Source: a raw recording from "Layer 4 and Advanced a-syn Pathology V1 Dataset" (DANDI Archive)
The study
Alpha-synuclein preformed fibrils, which seed Lewy-like aggregates, were injected into mouse primary visual cortex (V1), and neuronal calcium was imaged there in vivo: layer 4 at 3-6 months after injection, and another mouse line at a more advanced stage.

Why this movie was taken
It is one of many runs collected to follow V1 activity; nobody chose it for what it shows. Live Scnn1a-Cre:GCaMP8s mouse 1152, 3 months after injection; the file does not say whether it got fibrils or was a control. The run is labelled DG, read as drifting gratings; stimulus times are not stored. Two-photon imaging of GCaMP8s, mainly in layer 4 excitatory neurons; it brightens when they fire and does not label aggregates. Left: fluorescence, fixed contrast. Right: same field, dF/F against each pixel's 30th percentile in this clip, black 0% to white +93%; fine speckle is noise, embossed edges are tissue motion. Excerpt of 600 of 1500 raw frames (10 per second), 4 averaged per frame: 150 frames, 0.4 s apart, 0-59.6 s on the clip's own clock. Rigidly aligned and smoothed, so brief events are blurred. Spatial scale not recorded; the view may be rotated or mirrored.

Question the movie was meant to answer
Which cells in this field change their calcium signal during the visual stimulation run, when, and how are those changes distributed in space and time?

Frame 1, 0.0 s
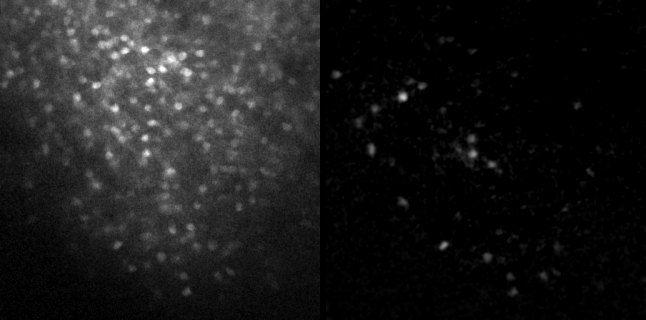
The cells here are mainly layer 4 excitatory neurons of V1, which receive visual drive from the thalamus, amplify it through connections with one another, and pass it on, largely to layer 2/3. When such a neuron spikes, calcium enters through voltage-gated channels, and GCaMP8s brightens within tens of milliseconds and fades more slowly, so each 0.4 s frame sums recent firing. In mouse V1, neighbouring cells often prefer different orientations, so gratings should recruit scattered subsets in turn. The run probes that recruitment three months after injection; whether this mouse carries fibrils is unknown, and the sensor would not show aggregates.

At this moment the network is sparsely active. Well over a hundred somata are visible, yet only about fifteen stand clearly above their own baseline, scattered among silent neighbours. Many of the brightest somata in raw fluorescence are dark in dF/F, so their brightness probably reflects expression, resting calcium or focus rather than current firing. Near the middle of the field, three neighbouring somata are raised together, with a faint haze beside them that could be active dendrites and axons or out-of-focus cells. Because the clip opens mid-response for these cells, their onset is unseen, and without stimulus times this could be grating-driven or spontaneous firing.

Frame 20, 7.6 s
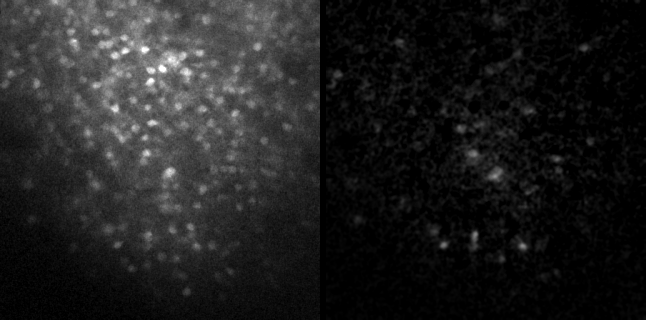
Different neurons take turns firing, while a few stay engaged or come back. The cell in the upper part of the active group that led at 0.0 s has largely faded by 2.4 s, as calcium is cleared once spiking stops. One cell near the deep-dark lower edge of the labelled population stays raised throughout, is strongest between about 2 and 4 s and then weakens, which fits sustained or repeated firing. In the central trio, one cell decays, falls silent and is active again now. Its neighbour is active near 4 s, quiet at 5.2 s and active again here. Such recurrence could be grating-driven, but spontaneous bursts would look similar.

A weak diffuse signal also rises from about 2.0 s and again from 5.6 s, with near silence between. This is probably summed activity in dendrites, local axons and out-of-focus cells. Several bright somata stay dark within it because they rise proportionally less than the tissue around them. Most keep or gain raw fluorescence compared with the lull, so a focus shift is not needed to explain them, although slight sideways movement at 2.8-3.2 s adds edges.

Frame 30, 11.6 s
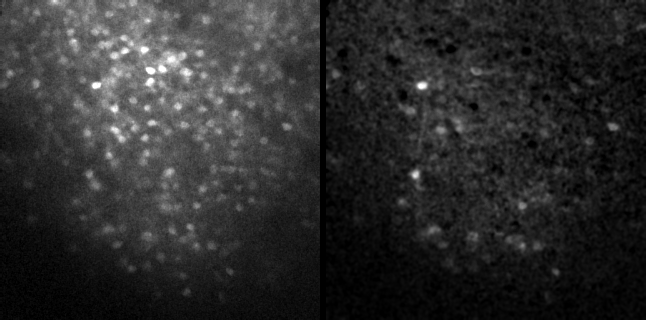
The local network falls almost silent and then re-engages, partly through lower cells that were active before and partly through new leaders. The central trio loses its calcium signal by 8.4-8.8 s, so its firing has stopped, and it does not lead the next episode. A lower-central neuron that was strong near 6.8 s is strong again at 9.6 s. From about 9 s a neuron on the flank of the dense upper group rises, holds through 10.8 s and then climbs steeply to 11.6 s, as repeated firing followed by a stronger burst would produce. A second cell, farther toward the deep-dark edge, rises mostly after 10.8 s. A thin process now shows between these two somata. It is probably a calcium-filled dendrite or axon, but its parent cell is uncertain and it does not prove that they are connected.

The diffuse signal returns from 9.2 s and covers most of the field by 11.6 s, consistent with broad neuropil activity. Many bright somata stay dark within it, but they are no dimmer in raw fluorescence than during the lull, so they are responding less than their surroundings. One soma shows only a lit rim, which could be sensor excluded from its nucleus or a small sideways movement at 11.2-11.6 s.

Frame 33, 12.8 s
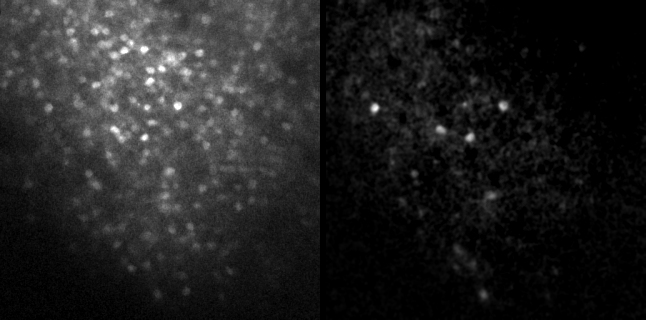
The network hands its activity to a new small set of neurons as the previous leaders stop firing. The upper-flank cell fades over about 0.8 s and the cell deeper toward the dark edge dims with it, as expected when spiking ends and calcium is cleared. By 12.0 s two neurons below the dense upper group rise together, one from a signal already moderate at 11.6 s. A cell on the outer flank is strongly active by 12.4 s, and one on the opposite side climbs through 12.8 s as the pair begins to weaken. These staggered onsets among silent neighbours suggest different inputs or tuning, but fit either grating-driven or spontaneous firing.

The diffuse signal declines in roughly equal steps from 11.6 to 12.8 s. Falling neuropil activity fits this gradual loss, but slight sideways movement and one region dropping just below baseline leave room for a small shift of the tissue too. The new responders also brighten as compact somata in raw fluorescence, so their activity is more secure.

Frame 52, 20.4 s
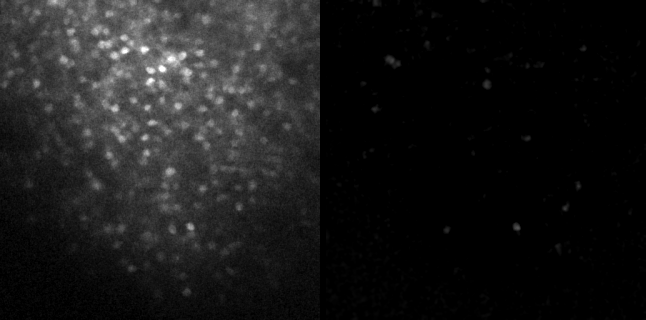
The network recruits one more broad set of neurons, then thins to a few cells whose calcium outlasts the rest. At 13.6 s a short string of neighbours on the opposite flank becomes active, while the pair below the dense group is still raised and fades only by about 16 s. By 15.2 s that string has largely given way to more scattered responders. This fits small groups with different tuning or inputs, and neighbours sharing some drive.

The outer-flank cell and its opposite counterpart weaken from 16.0 s. Two others, one in the upper flank and one on the lower opposite flank, surge at 15.6 s as the strongest responders of this stretch, stay active through the lull at 16.8-17.2 s and decline slowly to 20.4 s. A lower-central neuron near the sparse edge is very strong by 18.0 s, also brightening in raw fluorescence, and is still weakly raised at 20.4 s. GCaMP8s usually decays faster, so these slow fades probably include continued firing.

The diffuse signal drops from 16.0 s, partly returns at 17.6 s, and drops again by 20.4 s. Its lowest points so far, near 5.2, 8.8, 12.8, 17.2 and 20.4-20.8 s, lie about 4 s apart. Such regularity suggests pacing by stimulus cycles, though their timing is unknown.

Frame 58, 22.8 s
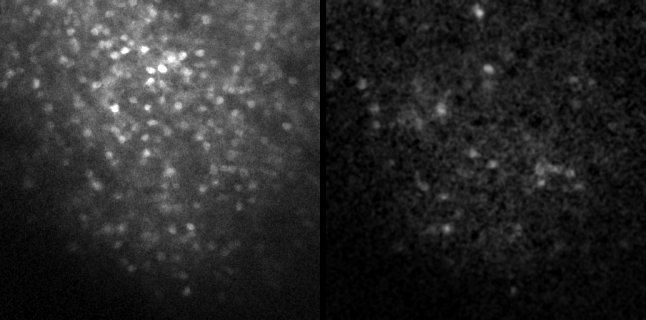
The network comes out of its lull by recruiting new neurons one after another, while the cells active during the lull fall quiet. The lower-central neuron brightens again at 20.8-21.2 s, supporting continued firing, then declines until little remains by 22.8 s. A mid-field neuron rises sharply at 20.8 s, stays raised to about 22.0 s and fades relative to its surroundings, consistent with a short run of spikes.

A neuron at the upper margin becomes active at 22.0 s and peaks at 22.4 s. A central cell peaks alongside it, and its close neighbour strengthens as that cell weakens. One neuron below the dense upper group and another within it are strongest at 22.8 s. These staggered onsets suggest differing inputs rather than one synchronous burst.

The diffuse signal returns at 21.2 s and strengthens from 22.4 s, probably partly neuropil activity. No bright soma falls below its raw level in the lull, and the tissue hardly moves, so movement explains little of it. The faint chain on the flank could be several weak somata or their processes.

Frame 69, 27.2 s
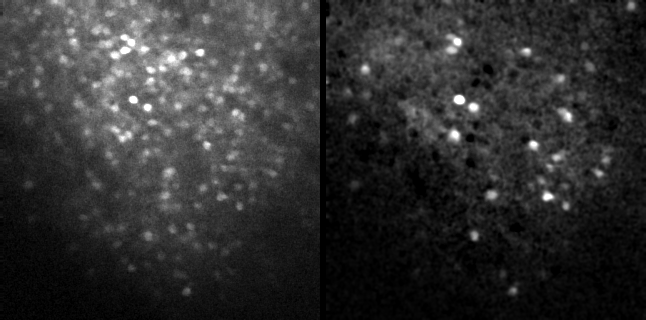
The network now recruits its strongest and most widespread set of this stretch, after a phase led by a few flank neurons and a brief dip. The neuron below the dense upper group that was active at 22.8 s peaks at 23.2 s and then fades. By 24.0 s one flank cell fires strongly, with somewhat weaker partners above and below it, and it stays active as the diffuse signal falls away at 24.8 s; it has weakened by 25.6 s.

By then a new scattered set is active: a close pair below the upper group, several cells within that group, a cluster beneath the pair and more neurons along the flank. Most of these dim at 26.4 s and many brighten again at 27.2 s. Repeated bursts to successive grating cycles or recurrent spontaneous firing could do this. The diffuse signal dips with them, and several raw-bright somata dim into dark holes at 27.2 s, falling below their raw level in the dip, so a small focus shift probably contributes here. However, a lower-central neuron peaks at 26.4 s, and the pair's balance reverses afterward, so uniform dimming cannot explain everything.

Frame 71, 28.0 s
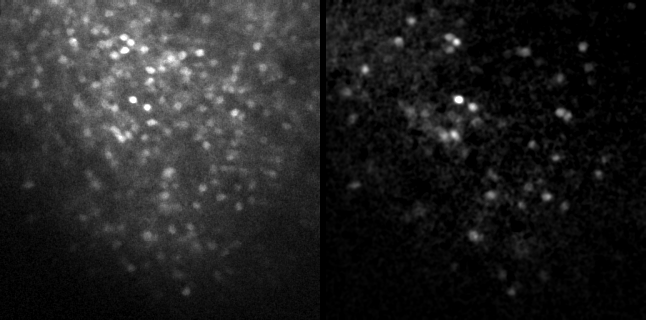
The broad recruitment is ending, leaving a few neurons with sustained calcium while several others join late. Most flank and lower-central responders weaken step by step through 28.0 s, consistent with spiking slowing or stopping and calcium being cleared. One member of the close pair below the upper group stays near the top of the range while its partner fades, so it probably keeps firing, although saturation hides any small decline.

Other cells rise against this trend. A neuron on the far upper flank and one on the opposite flank strengthen by 27.6 s, and a neighbour in the cluster beneath the pair strengthens by 28.0 s. These differences again suggest cell-specific drive, grating-evoked or spontaneous.

The diffuse signal collapses mostly after 27.6 s, when edge artefacts reveal movement. Some silent somata then look sharper in raw fluorescence, so a return of focus probably contributes alongside falling neuropil activity, and may exaggerate the fading of individual cells.

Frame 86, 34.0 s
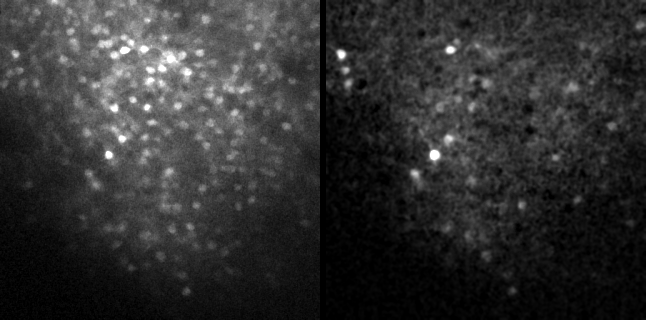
The network sinks into a lull of about a second after uneven re-engagements, then a new set of neurons takes over, while one cell stays active across the switch. Most late broad responders have weakened by 28.8 s. By 29.6 s a soma in the dense upper group, a flank cell and a lower-central neuron are strongly active, and the close pair brightens again, so its sustained response was interrupted.

The flank cell and pair dip at 30.8 s, partly recover at 31.2-31.6 s as a near-margin cell joins, and then fade. The upper-group cell stays high to 32.8 s, dips only slightly and is strong again at 34.0 s. GCaMP8s should decay well within 4 s, so this cell probably keeps firing.

At 32.8-33.2 s almost everything else is at or below baseline. From 33.6 s a short row of neurons below the upper group is active, one very strongly, with three more at the same-side margin. The diffuse signal returns across the field with them, probably partly neuropil. Bright somata gain raw fluorescence too, so defocus does not explain it, although such an abrupt change of set could include a small shift in depth. Either gratings or spontaneous activity could drive this switch.

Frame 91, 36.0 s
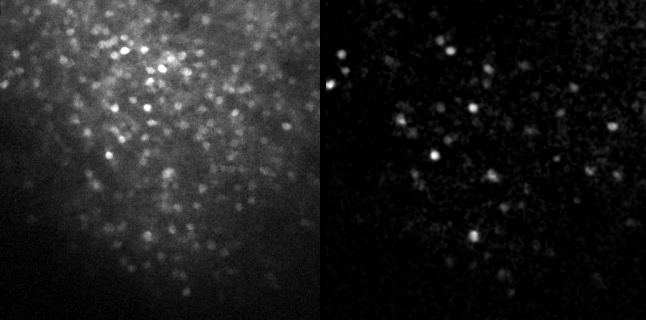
The network passes activity from the row below the upper group to a more scattered set, although the row's strongest neuron stays engaged. Its two row neighbours fade mainly between 34.4 and 35.2 s, whereas it remains bright and only begins to weaken late, so shared onset did not mean shared duration. At 35.2 s a mid-field neuron and one on the opposite flank become strongly active; by 35.6 s a cell in the upper group and others lower down have joined. A lower-central soma is still strengthening at 36.0 s. Along the near margin, activity shifts between neighbours as one rises and the earlier leader weakens.

The upper-group cell raised since 29.6 s declines but remains active, supporting continued or repeated firing.

The diffuse signal collapses across the field between 35.6 and 36.0 s, while compact responders remain. Somata lose raw fluorescence too, but the image neither shifts nor loses somatic detail, and nearly label-free tissue at the edge barely dims. Falling neuropil activity is therefore the likeliest main cause, and it arrives about 4 s after the previous collapse. Whether gratings drive this handover remains unknown.

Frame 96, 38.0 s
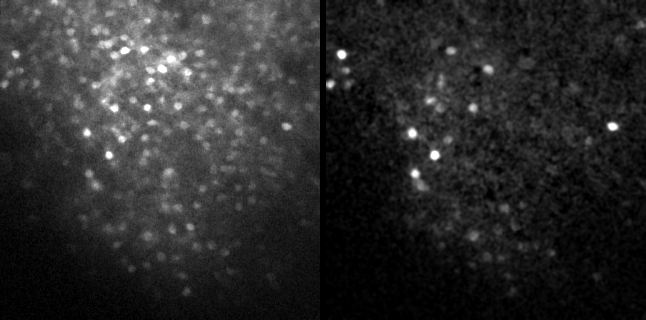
The network drops into a brief lull, then re-engages through a few flank neurons. The lower-central soma that was strengthening at 36.0 s loses most of its signal by 36.4 s, while the mid-field neuron fades more gradually to 37.2 s, as expected if spiking stops or slows at different times. One flank neuron dims but stays clearly active through the lull and strengthens again by 37.6 s, so it probably fired again before its calcium cleared.

A neuron on the opposite flank leads the recovery: it rises at 37.2 s, before the diffuse signal returns across most of the field. By 38.0 s it is joined by a cell at the far margin and two neighbours of the persistent neuron, which strengthen over two frames. Several also brighten in raw fluorescence, supporting real firing.

The shared dip and the weaker rebounds in other cells could partly reflect focus or light changes. The uneven recovery suggests selective drive, grating-evoked or spontaneous.

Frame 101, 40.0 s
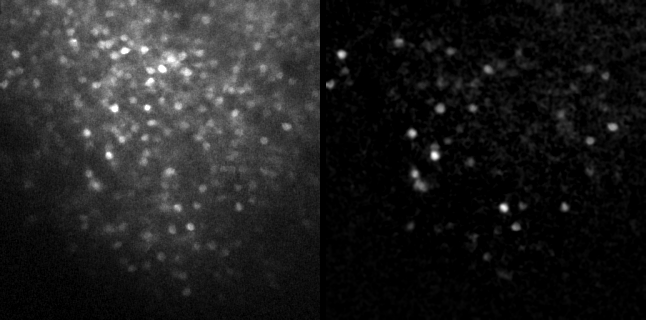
The network moves from a strong flank group to a later, more scattered set, without an intervening lull. Three flank neurons hold strong calcium to about 39.2 s and then weaken, consistent with firing slowing; a soma touching the lowest one peaks at 38.8 s, so even adjacent cells differ in timing. The lower-central neuron, barely raised at 38.0 s, climbs over two frames to a strong signal at 38.8 s and stays high, which fits continued firing.

Below the dense upper group, one cell fades as its close neighbour strengthens through 39.6 s. By then several neurons on the opposite flank and one near the upper margin have also joined. This staggered exchange suggests cell-specific drive, grating-evoked or spontaneous.

The diffuse signal collapses only between 39.6 and 40.0 s, 4 s after the collapse at 36.0 s, and nearly all active somata dim with it. The repeat favours a shared withdrawal of input, such as the end of a stimulus cycle, over a chance focus change, and the image does not shift. Their unequal dimming still suggests that they did not all stop together.

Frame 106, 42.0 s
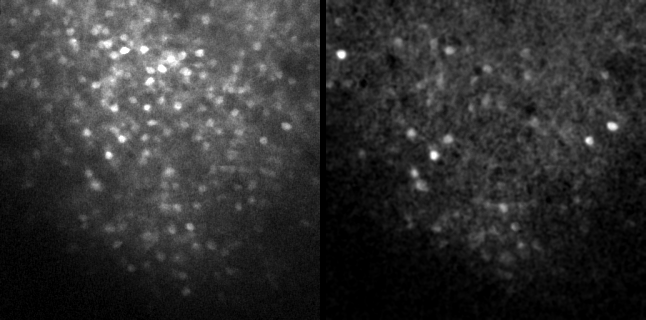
The network falls into another lull and begins to recover around the same flank groups rather than a wholly new set. By 40.8 s most responders are faint, including the lower-central neuron and the cells below the upper group, which fits slowing firing and calcium clearance. One flank neuron dims but remains clearly active, then strengthens again by 41.2 s, so it probably keeps firing across the lull.

A close neighbour of that neuron, barely raised at 41.2 s, becomes active at 41.6 s and also brightens in raw fluorescence. Two cells on the opposite flank, weak at 40.8 s, climb in steps and become strong by 42.0 s, as the far-margin cell jumps. They gain more than their surroundings, supporting renewed firing, grating-evoked or spontaneous.

The diffuse signal returns from 41.2 s and rises most after 41.6 s. The few dark somata within it are no dimmer in raw fluorescence than in the lull, so they simply respond less than the neuropil around them, and a focus shift is not needed.

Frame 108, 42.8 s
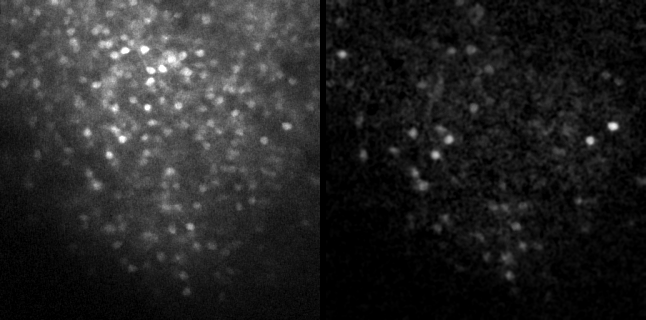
The network keeps its flank groups firing as the background fades, and activity shifts between close neighbours. The persistent flank neuron weakens over both frames but stays clearly active. The neighbour that joined at 41.6 s holds nearly steady while everything around it darkens, so it stands out more and is probably still firing. Two somata just beyond them hold to 42.4 s and then dim. The far-margin cell, which jumped at 42.0 s, declines in steps, as a brief burst followed by calcium clearance would produce. The two opposite-flank cells barely change, which fits continued firing.

A few cells join weakly: one within the dense upper group and one at the lowest tip of the labelled population, both from 42.4 s.

The diffuse signal falls over both frames, more gradually than the collapse at 40.0 s. Declining neuropil activity is plausible, though a focus or light change could contribute. Grating-driven and spontaneous activity remain indistinguishable.

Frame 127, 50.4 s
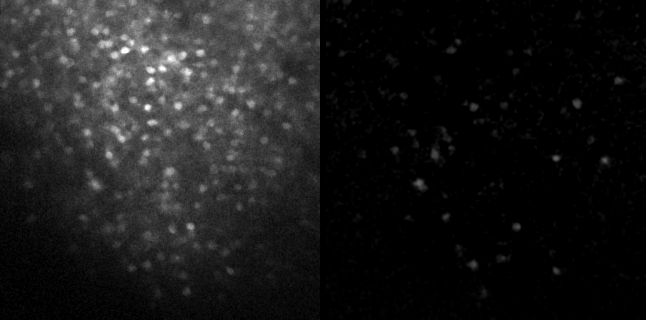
The network passes through two full lulls and a partial one at 48.0 s, with different neurons active in each phase. The two strong opposite-flank neurons of 42.8 s weaken stepwise to 45.2 s, as slowing firing and calcium clearance would produce. A lower-central neuron instead starts as that lull ends and is very strong from 45.6 s, also brightening in raw fluorescence, so its firing is secure; it then fades unevenly.

By 46.4 s the persistent flank neuron and a close neighbour have surged again. They dim by 48.0 s, while many cells above them become active as a string that peaks at 47.6 s. Another lower neuron is strong at 44.0 s, silent by 46.4 s and strong again at 48.0 s, which suggests separate bursts, grating-driven or spontaneous. A further flank soma jumps at 48.8 s.

The diffuse signal is present at 46.4 and 49.2 s but absent at 48.0 s. Somatic signals are also falling at 48.0 s, so the abundant compact responders are probably fading from firing just before rather than ignoring the drop. At 50.4 s only faint activity remains, including two flank somata that peaked at 49.6 s.

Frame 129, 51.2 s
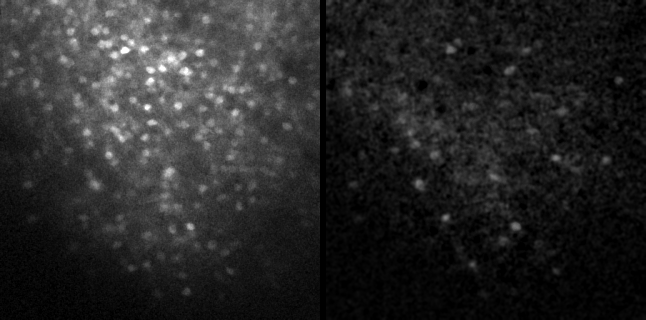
The network begins to leave its lull, but only weakly: the background recovers while few neurons fire strongly. A cell in the dense upper group strengthens by 50.8 s and stays raised, as does a soma on the flank. At 51.2 s another upper-group neuron, absent one frame earlier, becomes active and brightens in raw fluorescence too, so a new burst is likely. A central soma also rises within the haze over two frames, less securely. Meanwhile one isolated soma on the opposite flank, raised at 50.4 s, weakens against its surroundings, consistent with calcium clearance after brief firing. The lower flank cell and a lower-central neuron stay raised throughout, probably through continued firing.

The diffuse signal appears faintly at 50.8 s and covers most of the field by 51.2 s, so neuropil input may be returning. A few raw-bright somata become dark holes, but their raw fluorescence does not fall and the tissue barely moves, so they are only rising less than the neuropil around them. Small somatic gains inside the haze are therefore not clear firing.

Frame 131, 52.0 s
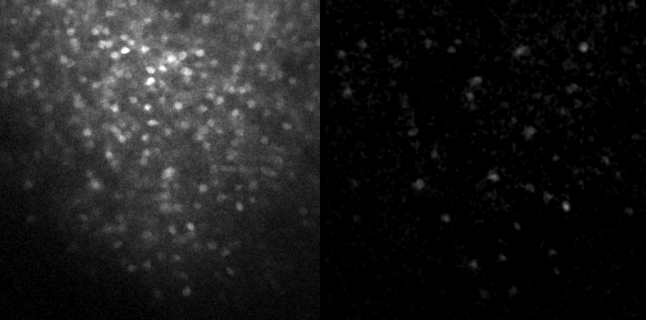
The network swaps its few active neurons for another scattered set as the background fades, so the recovery at 51.2 s does not develop into broad recruitment. The lower-central neuron that stayed raised through the lull dims in two steps to a faint trace, as slowing firing and calcium clearance would produce. The central soma that rose within the haze keeps most of its signal at 51.6 and 52.0 s while its surroundings darken, so it probably fired.

A mid-field neuron that was raised inside the haze at 51.2 s also holds, and stands out as the haze clears. By 52.0 s a lower opposite-flank cell, only faint one frame before, becomes the strongest responder; a cell near the upper margin and, more weakly, a close pair below the dense group join it. They brighten while their surroundings darken, supporting selective firing, grating-evoked or spontaneous.

The diffuse signal drops mostly by 51.6 s, and the dark holes vanish with it because the surrounding signal no longer rises above theirs. The tissue barely moves, so falling neuropil activity is the simplest reading.

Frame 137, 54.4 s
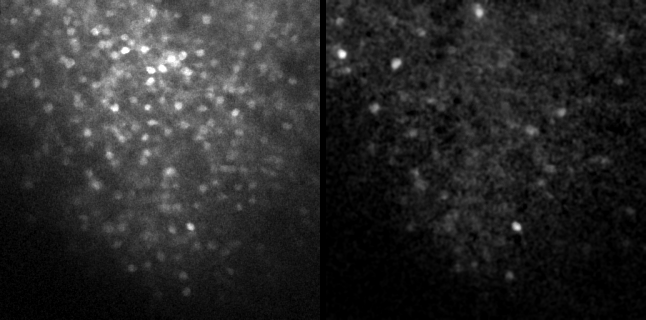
The network thins to its quietest at 52.8 s, then concentrates firing in a few neurons before others join. The strongest cell of 52.0 s and the close pair fade by 52.8 s, as calcium clears after firing slows. A lower-central neuron instead climbs from 52.4 s, while its surroundings are still darkening, and is very strong by 53.2 s. It also brightens in raw fluorescence and weakens only slightly by 54.4 s, so sustained firing is likely. An upper-flank neuron appears abruptly at 52.4 s, fades by 53.2 s and recovers by 53.6 s, suggesting two bursts.

The mid-field neuron fades as a close neighbour peaks near 53.2 s, and a soma at its position is active again at 54.4 s. A near-margin cell jumps at 54.0 s and an upper-margin cell at 54.4 s: staggered drive, grating-evoked or spontaneous.

The diffuse signal starts among lower-central cells at 53.2 s and spreads by 53.6 s. The tissue does not move measurably, and bright somata that look dark within the signal lose no raw fluorescence, so returning neuropil activity is more likely than movement or focus.

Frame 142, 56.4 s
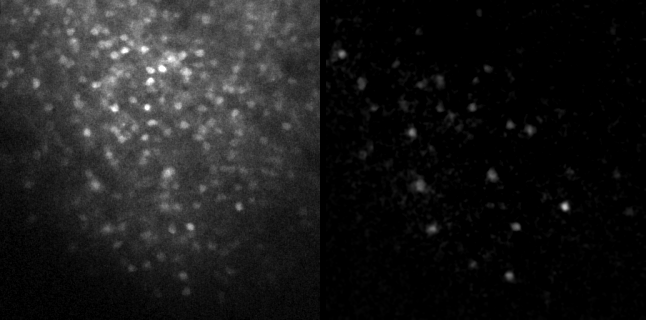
The network hands activity from the leaders of 54.4 s to a staggered set of mid-field and lower neurons, then heads toward another lull. The upper-flank cell fades first, and the upper-margin cell follows after 54.8 s. The lower-central neuron holds to 55.2 s and then declines, which fits sustained firing that slows, while a soma nearer the lower tip strengthens at 54.8 s and stays raised.

A mid-field neuron strengthens through 55.2-55.6 s, and its close neighbour joins only at 55.6 s. A central soma climbs from 55.2 s to a peak at 56.0 s, when a flank cell jumps; that cell also brightens in raw fluorescence, so a burst is likely. On the opposite flank, a soma raised at 54.8 s nearly vanishes by 56.0 s and recovers at 56.4 s, probably through renewed firing, because almost everything else is dimming.

The diffuse signal fades stepwise from 54.8 s, then collapses at 56.4 s. Waning neuropil activity fits the slow phase; a focus or light change may add to the abrupt one and exaggerate somatic fading.

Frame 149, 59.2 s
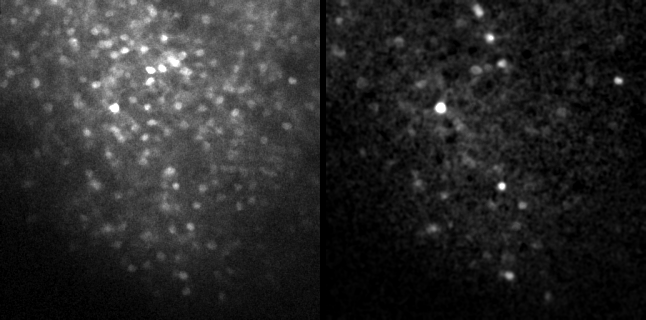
The network passes through a near-silent lull and then concentrates strong firing in a few neurons that start at different times. By 57.2 s the previous responders, including the flank cell that jumped at 56.0 s, are faint, as slowing firing and calcium clearance would produce. A small central soma beside a fading neighbour brightens in steps from 56.8 s, before the diffuse signal returns. It is very strong by 57.6 s and stays so, which fits sustained firing. A far-margin cell jumps at 57.6 s and weakens mainly by 59.2 s.

By 58.0 s three neurons in a row, from the upper margin into the upper group, are active, as is a lower-flank cell that soon fades. Thin processes, probably calcium-filled dendrites or axons, extend from the middle one of the row. As the row weakens, a flank soma of that group, which has climbed in steps since 58.0 s, reaches the top of the range at 59.2 s, also brightening in raw fluorescence, so growing or repeated firing is likely, grating-evoked or spontaneous.

The diffuse signal returns from 57.6 s. Many bright somata look dark within it by 58.4 s, but most are no dimmer in raw fluorescence than during the lull and the tissue hardly moves, so they mainly rise less than the neuropil around them.

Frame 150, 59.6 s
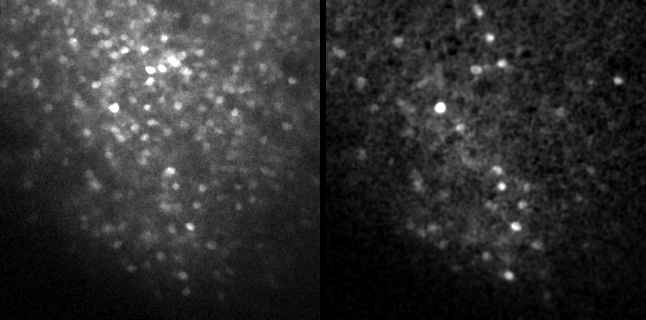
The network is still recruiting when the clip ends: established responders keep firing while a few neurons join. The flank soma that climbed to 59.2 s stays at the top of the range, so its firing probably continues, although saturation hides any small change. The small central soma weakens slightly after about 2 s of strong signal, as its adjacent neighbour brightens. That neighbour lights up as a crescent, so some of its gain could be movement. A lower-central neuron gives the clearest new response, jumping from barely raised to strong within one frame and brightening in raw fluorescence too, as a burst would produce. A soma just below the flank cell rises more modestly. One lower-flank cell fades, and the middle cell of the upper row keeps declining.

The diffuse signal rises by about half, and somata keep their contrast against it, so defocus does not explain the weaker gains. Over the minute, small staggered groups recur without one fixed sequence of cells, yet the diffuse signal and many somata dip about every 4 s. That regular pace points to a stimulus cycle, although no stimulus time confirms it.

